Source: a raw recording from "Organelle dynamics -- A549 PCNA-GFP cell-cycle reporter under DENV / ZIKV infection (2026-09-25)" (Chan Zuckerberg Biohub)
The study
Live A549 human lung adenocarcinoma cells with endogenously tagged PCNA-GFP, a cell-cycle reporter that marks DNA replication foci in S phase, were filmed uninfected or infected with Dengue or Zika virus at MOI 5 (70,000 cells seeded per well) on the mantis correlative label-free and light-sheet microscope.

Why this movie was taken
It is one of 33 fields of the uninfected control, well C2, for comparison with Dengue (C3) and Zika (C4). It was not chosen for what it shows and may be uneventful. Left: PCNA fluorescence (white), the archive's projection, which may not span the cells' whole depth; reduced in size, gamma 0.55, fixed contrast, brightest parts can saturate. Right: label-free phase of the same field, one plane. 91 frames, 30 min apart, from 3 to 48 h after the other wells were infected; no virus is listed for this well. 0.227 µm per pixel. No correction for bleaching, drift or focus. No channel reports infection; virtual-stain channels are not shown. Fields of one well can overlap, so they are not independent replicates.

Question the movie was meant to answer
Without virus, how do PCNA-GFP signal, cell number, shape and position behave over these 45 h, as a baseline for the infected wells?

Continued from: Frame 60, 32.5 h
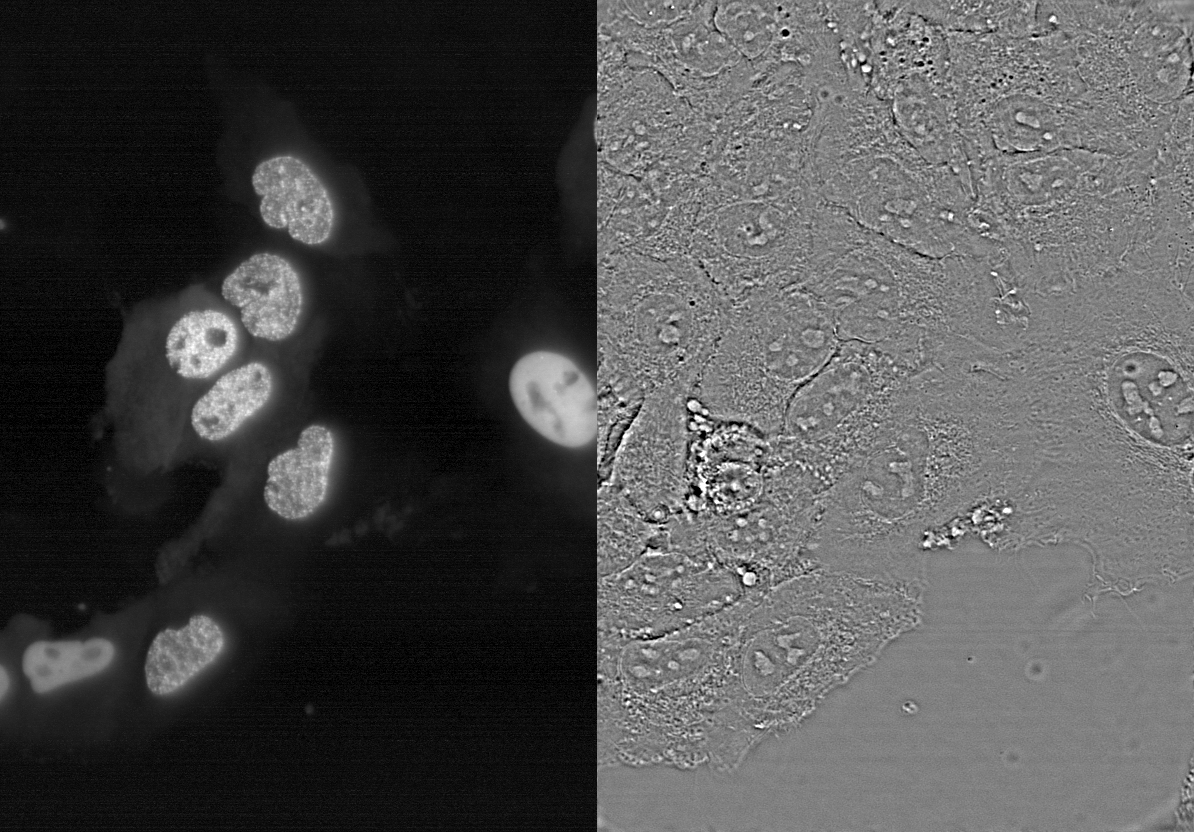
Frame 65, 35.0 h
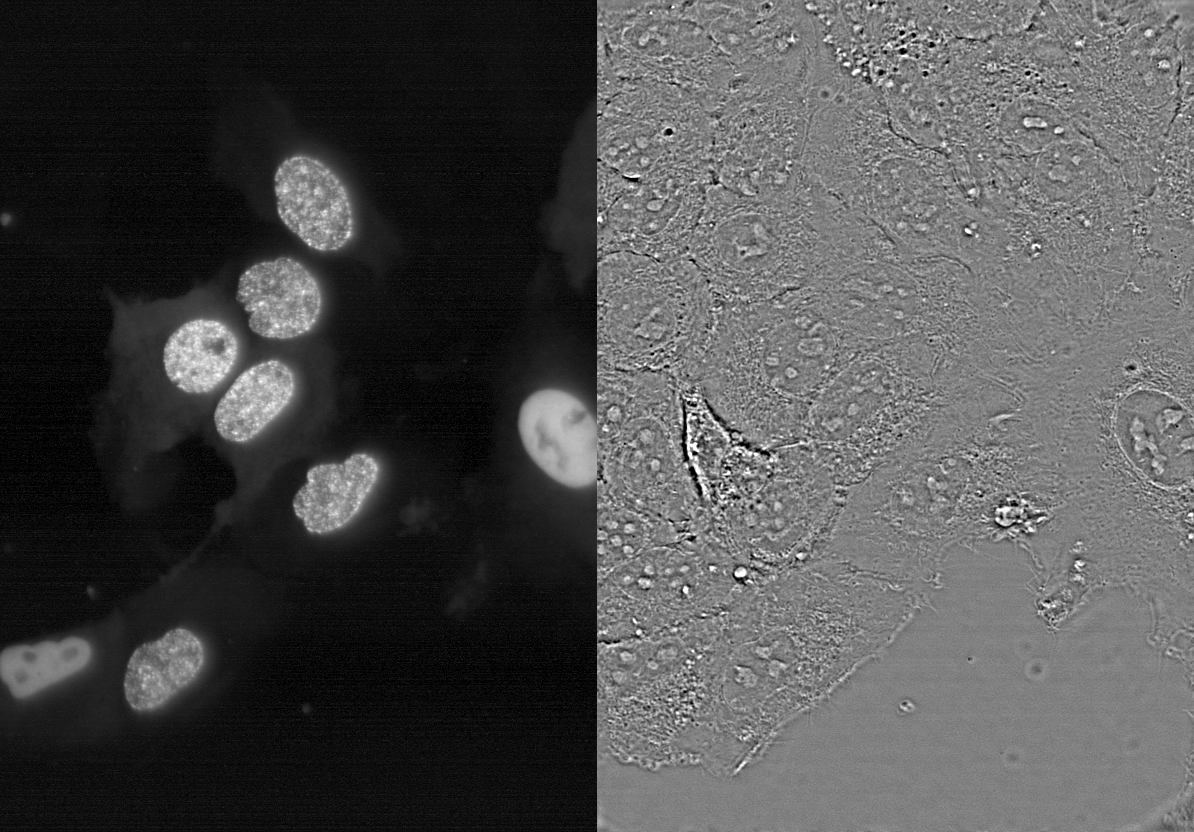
The S-phase cells advance their replication program while the right-hand cell waits in G2. About 8–11 h after entry, the four earlier starters gather PCNA into brighter, separate spots, clearest by 34–35 h in the top nucleus and the lobed one below, as expected when replication moves toward later-replicating chromatin. The two later starters keep a dense, fine mesh. In the round one it fills most dark gaps around one persistent nucleolar gap. The top nucleus also loses its notch, so lobing is reversible.

The right-hand cell has held smooth PCNA for about 3.5 h without rounding, longer than the upper pair's G2. The lower-left daughter stays smooth about 12 h after birth, probably in extended G1.

Where the large neighbour domed up, two nuclei lie close together by 33.5–34 h, so it too probably divided. The compact sisters stop blebbing and stretch into a tapered, angular outline attached to their neighbours by 33.5 h. That supports survival, though they have not flattened normally. The labelled process between the islands thins to a strand, and the inlet's margin ruffles and folds back rather than closing.

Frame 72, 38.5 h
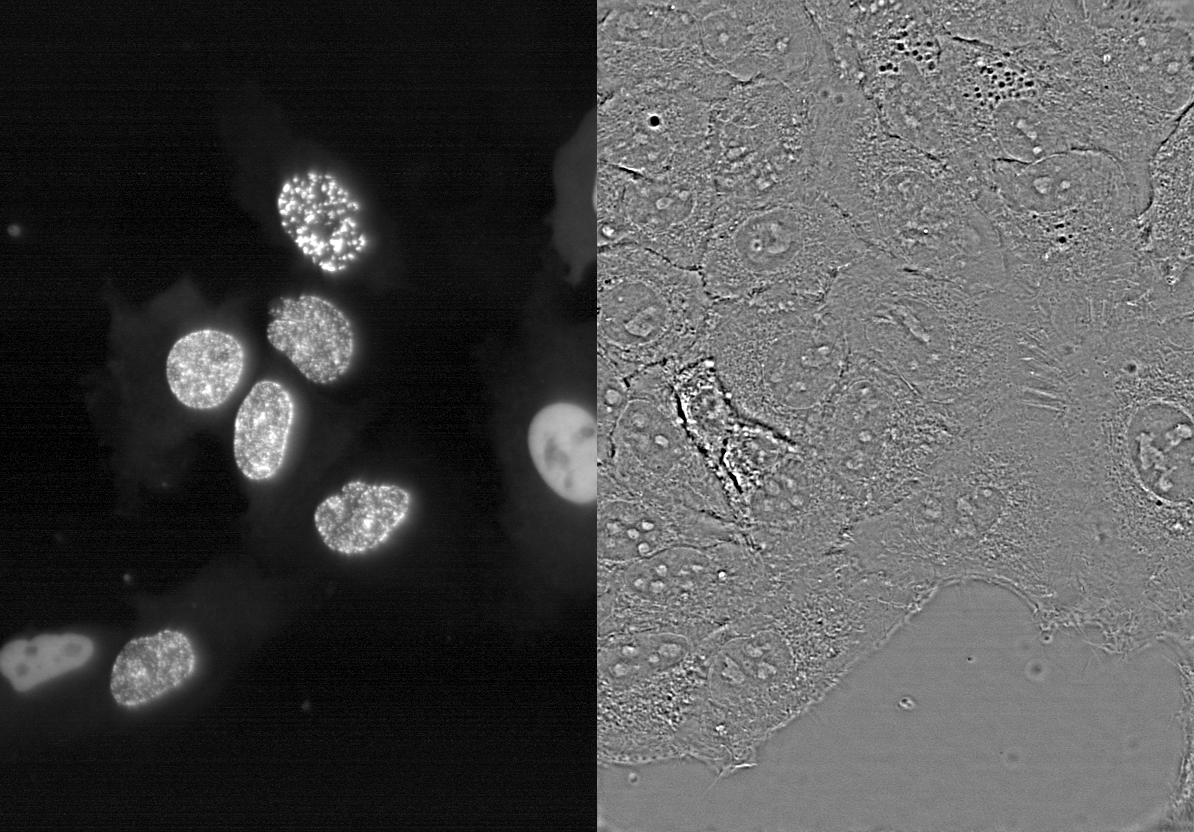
The top nucleus moves into late S. From 36 h its PCNA collects into ever larger, brighter clusters while the nucleoplasm between them darkens, as most clamps concentrate at clustered late-replicating chromatin. It is about 14.5 h past entry, whereas the first-cycle pair finished in about 13 h. Its probable sister still has a fine mesh after about 12 h, and the lobed nucleus, an early starter, has only begun to brighten at its rim and folds. S-phase tempo therefore differs between cells, beyond their G1 differences. The elongated later starter also gains rim foci, and PCNA fills much of its round neighbour's last nucleolar gap.

The right-hand cell has now held smooth PCNA for about 7 h, the longest G2 here, suggesting delay or arrest. The lower-left daughter remains smooth over 15 h after birth, in long G1 or quiescence.

Several unlabelled upper cells now carry clusters of dark, round droplets beside their nuclei, larger and more distinct than at 30–33 h; lipid storage is a guess.

The labelled strand between the islands disappears by 36 h. The inlet's ruffled margin settles into a smooth concave arc, probably under actomyosin tension. The compact sisters again show as two separate cells, still attached more than 26 h after they separated, so both have survived.

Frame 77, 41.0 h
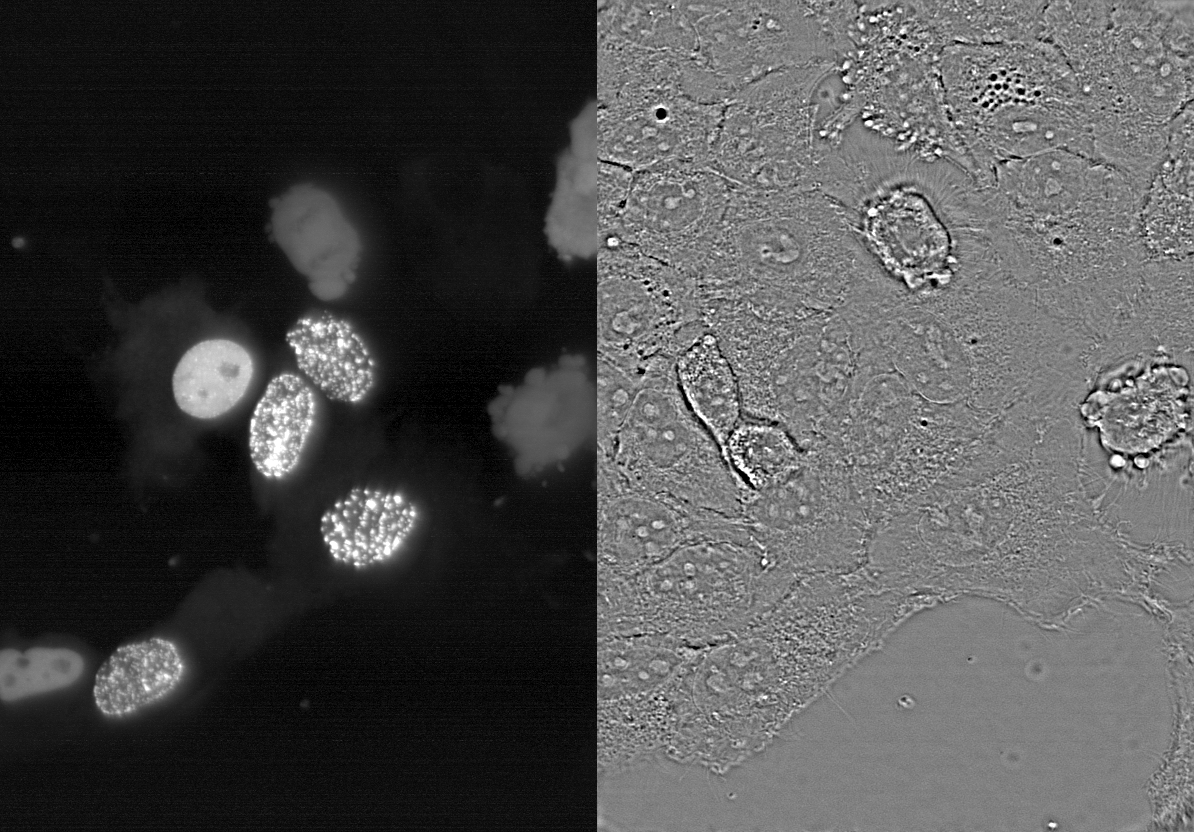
Three labelled cells leave interphase, and at least two are dividing. The top nucleus finishes S phase: its clusters thin to isolated spots at 39 h and vanish by 39.5 h, about 15.5 h after entry. By 40 h PCNA is leaking into a still-spread cytoplasm while the nuclear outline and nucleolar gap persist, so the nuclear barrier is probably failing before the cell rounds. By 41 h the cell has contracted onto retraction fibres and is blebbing, and PCNA is excluded from two separate bars, probably sister chromosome sets already parted in anaphase.

Another labelled cell, at the right edge, rounds at 39.5 h and is two apposed bodies at 40 h, probably cleaving across the field border.

The right-hand cell rounds at 40.5 h as PCNA spreads through it, then blebs at 41 h; whether it divides is still open. Its G2 was therefore delayed about 9 h, not permanently arrested.

The round later starter loses its foci and regains nucleolar gaps at 40–40.5 h, only about 10 h into S, without visible large late clusters: rapid completion, or early clamp unloading. The elongated, lobed and second nuclei instead build coarse clusters. The lower-left daughter remains smooth.

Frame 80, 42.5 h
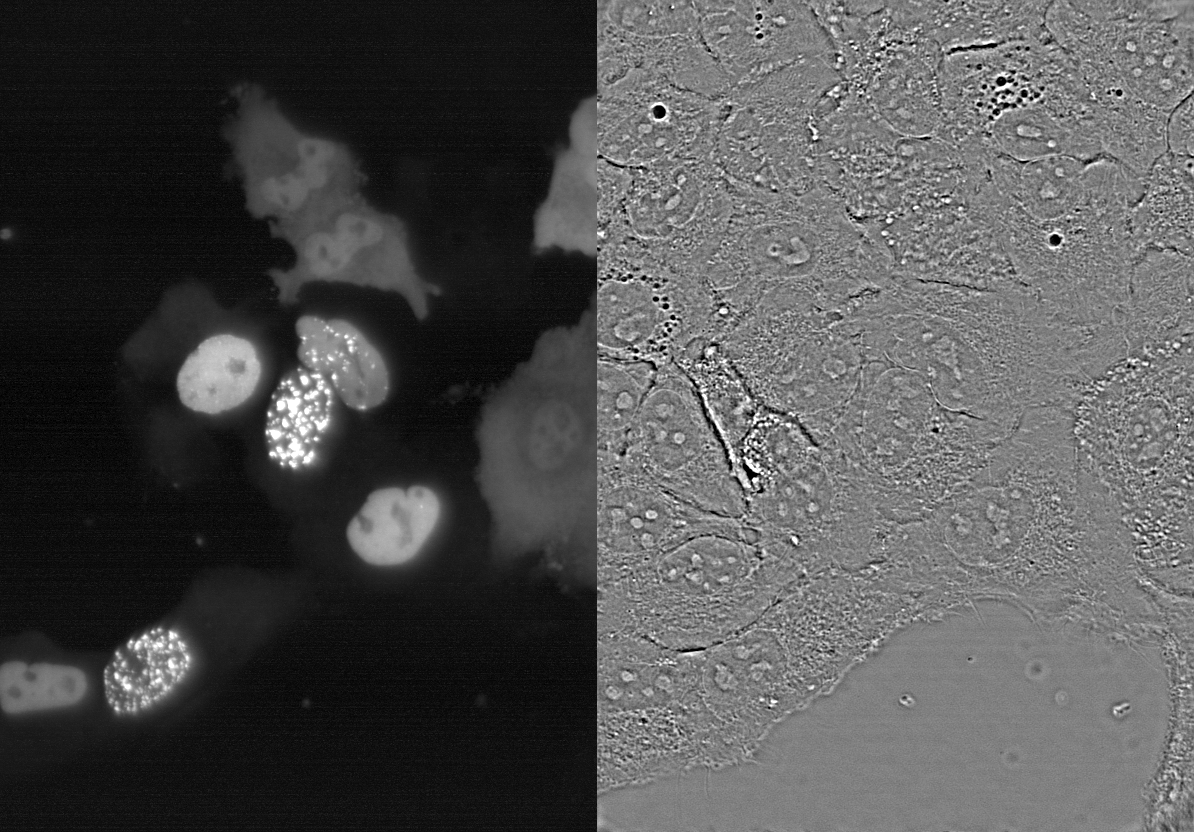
The top cell has divided, settling its fate. By 41.5 h its blebbing body has spread into two daughters, and by 42 h PCNA shows two nuclei with nucleolar gaps, faintly brighter than the cytoplasm, as import resumes in early G1. Born near 18.5 h, this cell took about 22.5–23 h per cycle, slightly longer than my estimate.

The right-hand cell also leaves mitosis, flattening behind shed-looking blebs, but only one nucleus is clear, and it is much smaller than the G2 nucleus was. Its sister may lie outside the field; exit without division is less likely but not excluded. The pair at the right edge flattens too.

Two more cells finish DNA replication abruptly. The lobed nucleus loses its clusters between 41 and 42 h, about 18–18.5 h after entry; the top cell's probable sister keeps dense clusters at 42 h, but only scattered spots in a smooth pool at 42.5 h. This final unloading takes about an hour or less, so S-phase differences arise earlier. The elongated nucleus keeps building large clusters. The round nucleus stays smooth, consistent with G2; the lower-left daughter remains unreplicated.

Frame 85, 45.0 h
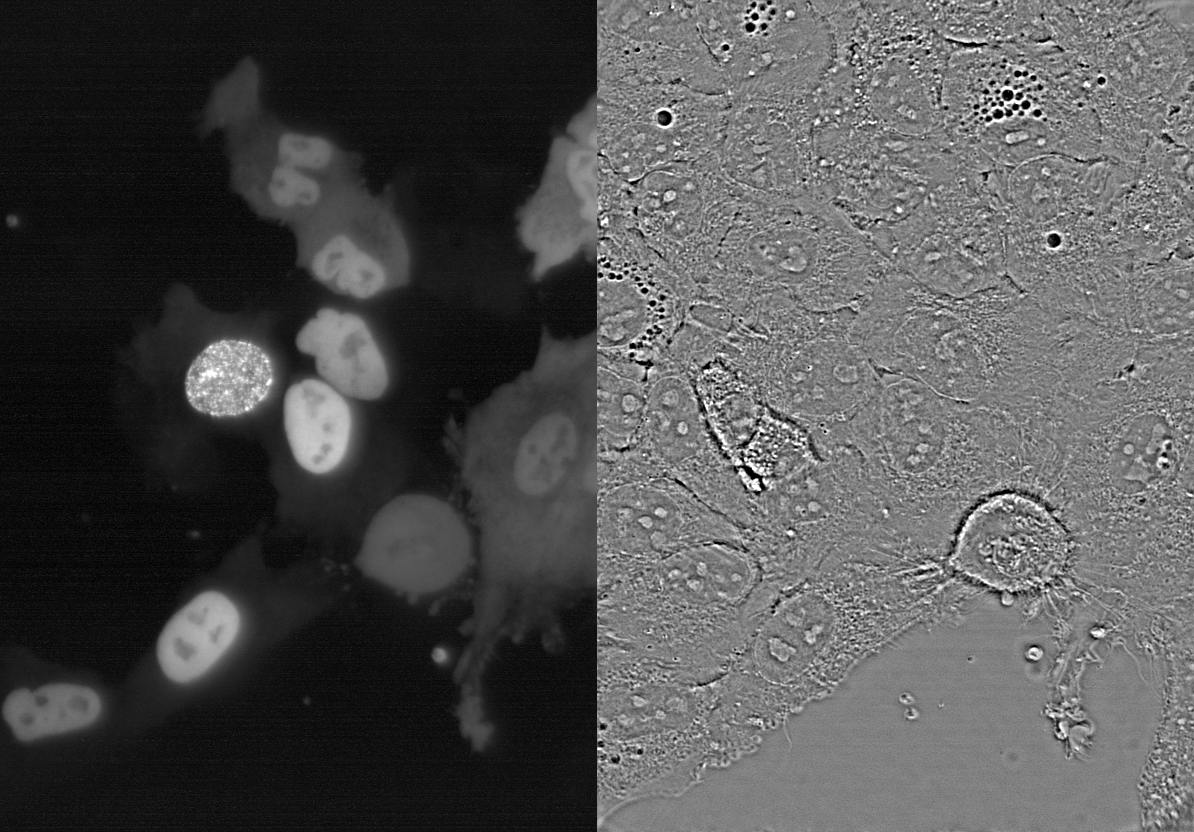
Three nuclei complete replication almost together while a fourth resumes it. The top cell's probable sister is smooth by 43 h; the elongated nucleus and the lower replicating one lose almost all their clusters by 43.5 h, again about an hour of final unloading. For the elongated cell that makes S about 14.5 h.

The round nucleus forms dense foci between 43 and 43.5 h, filling its nucleolar gaps, and keeps them to 45 h. My G2 reading therefore looks wrong: it may have paused in S and restarted, or begun re-replicating without division. It returns to the fine, gap-filling pattern it had before, not the coarse pattern of its first entry, which favours a restart, but PCNA alone cannot decide.

The lobed cell enters mitosis after about 3 h in G2. Between 44.5 and 45 h its PCNA disperses as the nuclear envelope fails and the cell rounds onto retraction fibres, with a faint PCNA-free bar that is probably its metaphase plate.

The top daughters keep reconcentrating PCNA in G1 nuclei; the upper one's is split into two lobes or two nuclei. The right-hand cell pushes a long, ruffling process into the bare inlet. The lower-left daughter has stayed unreplicated for about 22 h and its nuclear PCNA has dimmed by roughly a third since 32 h, favouring quiescence: tagged PCNA falls on cell-cycle exit in several lines, though not in HeLa [PMC5464964].

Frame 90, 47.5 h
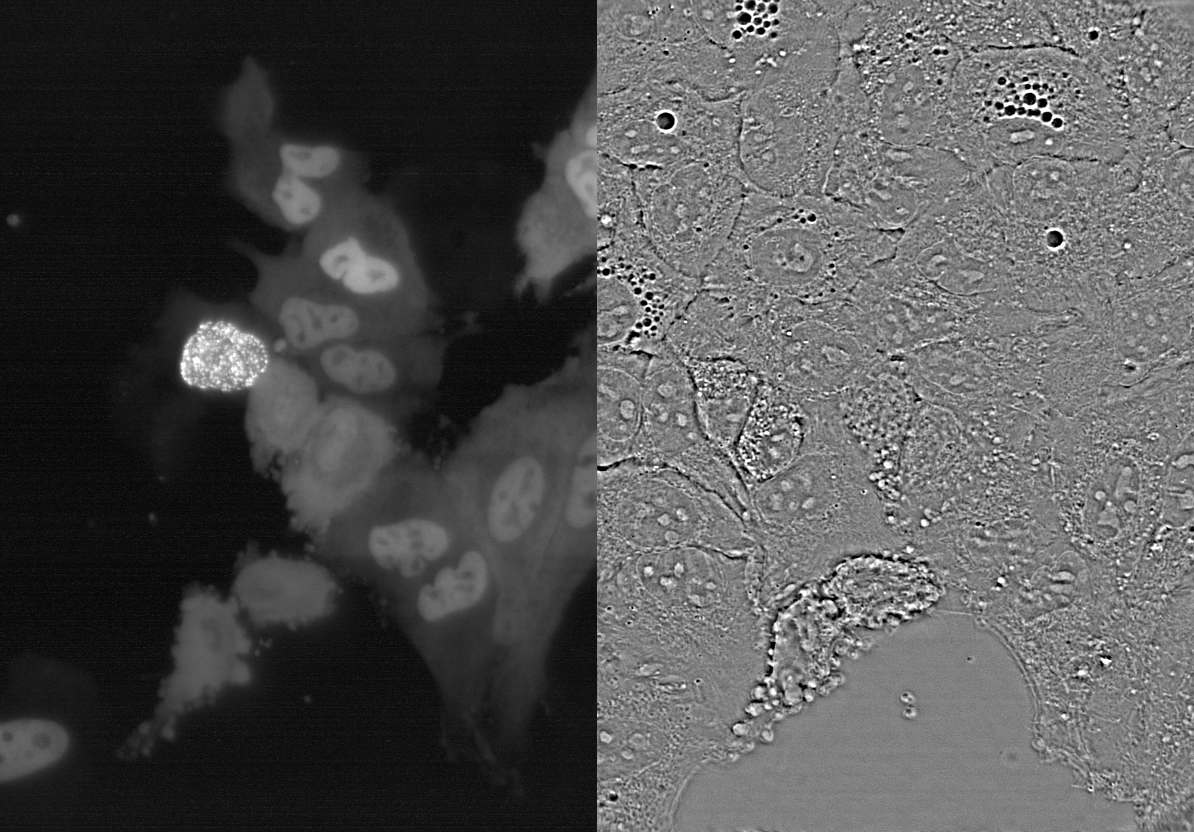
Four labelled cells divide in quick succession, each leaving interphase after about 2–3.5 h in G2. The lobed cell cleaves by 45.5 h and re-forms two nuclei by 46 h. The top cell's probable sister loses its nuclear barrier at 45.5 h, furrows at 46 h and has two nuclei by 46.5 h. The elongated cell disperses its PCNA at 46.5 h, rounds by 47 h and forms two bodies by 47.5 h; the lower cell rounds and splits alongside it. Envelope failure to cleavage takes about an hour or less. Born near 17.5–19 h, these cells took roughly 27–30 h, so my 20–22 h estimate was too short for most of this generation.

The round nucleus instead keeps dense foci and becomes indented as its neighbour rounds, so it is still loading PCNA while its probable sister divides. The lower-left daughter remains smooth and keeps dimming.

Beside the right-hand cell's nucleus a second one, equally bright in an equally labelled cytoplasm, comes into view at the field edge from about 45.5–46 h. It is probably the missing sister, so the cell with the 9 h G2 most likely divided.

An unlabelled upper-right cell rounds, appears paired at 46.5 h, then flattens, probably a division. The compact sisters look flatter, with nuclei visible, so both are alive.

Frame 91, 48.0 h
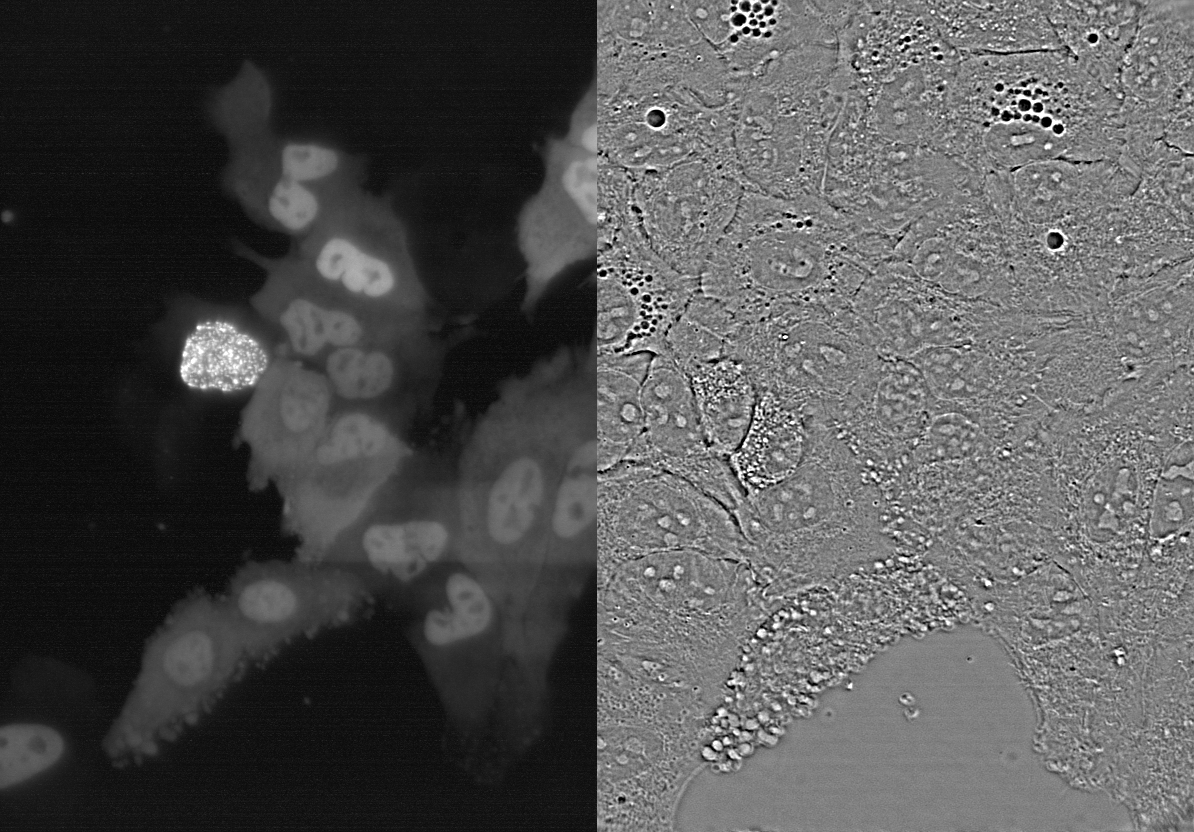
The last two mitoses both end in paired daughters, and their nuclei become functional compartments again within about half an hour. PCNA now stands out above the cytoplasm in all four, around nucleolar gaps that were faint or absent at 47.5 h, as expected once re-formed envelopes resume import. The substantial cytoplasmic pool that remains suggests import is incomplete. The lower daughters flatten into a broad sheet along the bare inlet, shedding or retracting blebs at its margin, so mitotic rounding is reversed almost as fast as it began.

The round nucleus keeps its dense foci about 4.5 h after they reappeared, so restart and re-replication remain unresolved. The lower-left daughter is still smooth, about 25 h after birth. The compact sisters stay apposed and attached about 36 h after they separated: alive, but never fully spread.

As a baseline, these uninfected labelled cells mostly cycle and divide repeatedly, with none clearly dying, but S and G2 lengths vary widely and one cell does not replicate. A single slow or paused cell in an infected well would therefore not by itself indicate a viral effect.

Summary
PCNA-GFP reads out each labelled cell's cycle: it is diffuse in G1 and G2, gathers into foci while clamps are loaded on replicating DNA, and spreads through the cell once the nuclear envelope fails. At 3 h two nuclei were replicating and two were not. The latter entered S at 3.5 and 4.5 h, passed from fine foci to large late clusters over about 12.5–13 h, and divided at about 18–18.5 h; the other two divided at about 17.5 and 22–23 h. Six followed daughters re-entered S between 23.5 and 30.5 h. Five of these divided at 41–47.5 h, after cycles of about 22.5–30 h. A cell that entered from the right spent about 9 h in G2 and then most likely divided. Final clamp unloading took an hour or less, and mitosis about an hour or two. Two daughters diverged: one never showed foci and dimmed, and one lost its foci near 40–40.5 h and regained them at 43–43.5 h. Cells without visible tag divided too, for example at 7–7.5, 11.5–12, 25.5–26.5 and 31–31.5 h. Meanwhile cells spread, crawled and merged their islands by 30.5 h, leaving a small bare inlet by 48 h.

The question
Partly. Labelled nuclei rose from 4 at 3 h to about 16 at 48 h, through two rounds of division plus cells entering from the side. Total cell number was not counted, and most cells carry too little tag to stage. PCNA cycled between smooth (3, 23 h), finely focal (32.5 h), coarsely clustered (42.5 h) and post-mitotic (48 h) states. Cells mostly stayed flat and attached except during brief rounding and blebbing, although one pair of unlabelled daughters stayed compact for about 36 h. Bare substrate fell from about 45% of the field at 3 h to 22% at 30 h and 9% at 48 h. No labelled cell clearly died. One field gives a handful of related lineages, so the spread of timings is a guide, not a population baseline.

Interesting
1. The round nucleus regained dense foci after about three hours of smooth PCNA, without dividing, while its probable sister divided. It returned to the fine pattern it had left, which favours a paused S phase, but re-replication is possible. The event is clear, its cause is not. Pulsed EdU, DNA content and a geminin/CDT1 reporter would separate these.

2. The lower-left daughter showed no foci for about 25 h and lost roughly half its nuclear PCNA after 32 h, although it also moved toward the field corner, where illumination may differ. Spontaneous p21-dependent quiescence is known in TP53 wild-type lung cancer lines, a panel that included A549 [PMC11876327]. Quiescence is likely here, not shown; a p21 or CDK2 reporter would test it.

3. Dark, round droplets become distinct in several unlabelled or weakly labelled cells at about 33–36 h and enlarge to 48 h, and they also increase in three other uninfected fields of this well. They may be lipid droplets, accumulating with crowding or medium depletion, or vacuoles; identity is a guess. Neutral-lipid dye and refreshed medium would test this. It matters because Zika and Dengue are known to alter lipid droplets [PMC7662613], so this uninfected change could confound comparison.

Nuclei are also repeatedly lobed after division (23 and 48 h) and mostly rounder by late S or G2 (42.5 h), perhaps because new envelopes fold until growth fills them; lamin imaging would test that.

